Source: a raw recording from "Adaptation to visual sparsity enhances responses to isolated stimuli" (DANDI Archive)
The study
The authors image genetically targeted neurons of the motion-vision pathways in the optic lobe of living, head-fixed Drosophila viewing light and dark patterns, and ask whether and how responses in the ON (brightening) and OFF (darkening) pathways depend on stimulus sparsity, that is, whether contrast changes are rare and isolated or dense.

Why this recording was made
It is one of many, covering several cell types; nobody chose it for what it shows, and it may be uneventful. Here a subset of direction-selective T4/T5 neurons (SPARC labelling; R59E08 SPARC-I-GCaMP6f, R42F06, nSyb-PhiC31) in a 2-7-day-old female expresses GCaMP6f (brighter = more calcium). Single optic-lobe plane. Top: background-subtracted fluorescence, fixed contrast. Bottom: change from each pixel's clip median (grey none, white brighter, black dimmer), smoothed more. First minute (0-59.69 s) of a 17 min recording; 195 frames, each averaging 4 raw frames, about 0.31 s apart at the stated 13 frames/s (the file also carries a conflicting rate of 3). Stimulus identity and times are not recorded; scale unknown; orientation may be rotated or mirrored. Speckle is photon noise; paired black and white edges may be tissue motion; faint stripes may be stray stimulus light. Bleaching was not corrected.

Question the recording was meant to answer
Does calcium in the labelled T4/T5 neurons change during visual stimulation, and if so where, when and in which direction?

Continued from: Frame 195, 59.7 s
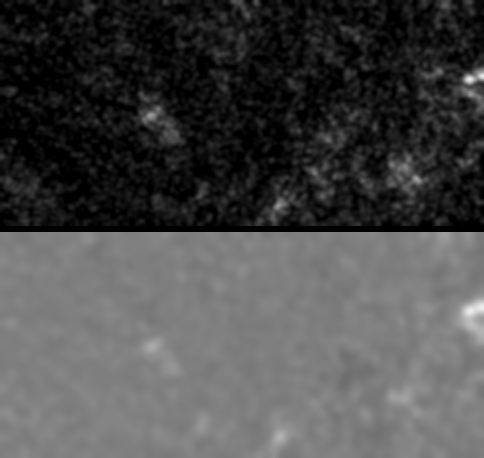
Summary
T4 and T5 neurons compare contrast changes between neighbouring visual columns, T4 for brightening and T5 for darkening (PMC7069908). When synaptic drive depolarises them, voltage-gated calcium channels open and GCaMP6f brightens.

Here a few labelled arbors took up calcium in turn while most stayed near rest. An outer tuft was loaded from 0.6 to 3.4 s, at 7.7–8.0 s, from 26.8 to 32.6 s and at 57.2–58.2 s. A separate arbor at the plane's edge was active at 8–11, 13.2, 33.5 and 59.7 s. The beaded cell rose at 12.3 s, cleared, and rose again at 14.8 s and, more weakly, at 21–23 s. A sparser-side cell with a long neurite was active at 8.9, 11.4 and 29.8 s; a differently shaped arbor overlapping it was loaded at 23.7 s, and neighbouring branches at 35.1 s. Another arbor below the tuft took up calcium at 25.2 s, and large loads appeared at 47.7–48.0 s between the two sides and at 50.2 s in a cluster that resembles the beaded cell but lies beside it. Activity was almost absent from about 16 to 21 s and from 36.3 to 42.5 s. Most loads fell back with time constants of roughly half a second to one and a half seconds once entry stopped, through extrusion and indicator unbinding.

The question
The movie answers it partly. Calcium in the labelled neurites clearly changes, almost always as a transient rise from a low baseline, in small arbors scattered across the plane. The one lasting fall, in the sparser-side patch from about 40 to 57 s, coincides with tissue displacement and is not convincing as a calcium drop.

The stimulus was not recorded, but photon noise in unlabelled tissue cycles about every 25 s. It rises at 7.7–11.4, 32.6–37.5 and from 58.2 s, and falls at 21–26 and 46.5–51 s, probably because screen light reaches the detector. Many arbors become active during or soon after these changes. The edge arbor did so after all three rises, and the tuft was active almost only while noise was low. The plane was quietest late in the steady, high-noise periods. This favours visual drive for part of the activity. It does not prove it: loads also occur at other times, many sites respond in only one cycle, and screen light is inferred. Direction selectivity, T4 versus T5 and stimulus sparsity cannot be assessed.

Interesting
1. Particular arbors keep to particular parts of the light cycle: the edge arbor after rises, the tuft during low periods. They could differ in contrast preference or receptive-field position. With two and a half cycles, my confidence is low to moderate. Recorded stimuli over the full 17 min, with T4- and T5-specific labelling, would test this.

2. Neighbouring compartments follow different time courses. At 25.2–28.3 s the tuft gains calcium as the arbor below it fades, and at 48.9 s a stem outlasts its side branches. This could mean local input or clearance, or overlapping cells. I have low to moderate confidence. Volumetric imaging of single labelled cells would separate these.

3. Load duration varies, from about a second in the beaded cell to plateaus of three seconds or more in the tuft, which can end within about half a second. Sustained or repeated input fits such plateaus better than slow clearance, though focus shifts affect amplitudes. Repeated identical flashes and moving edges, with darkness controls and motion-corrected imaging, would help.

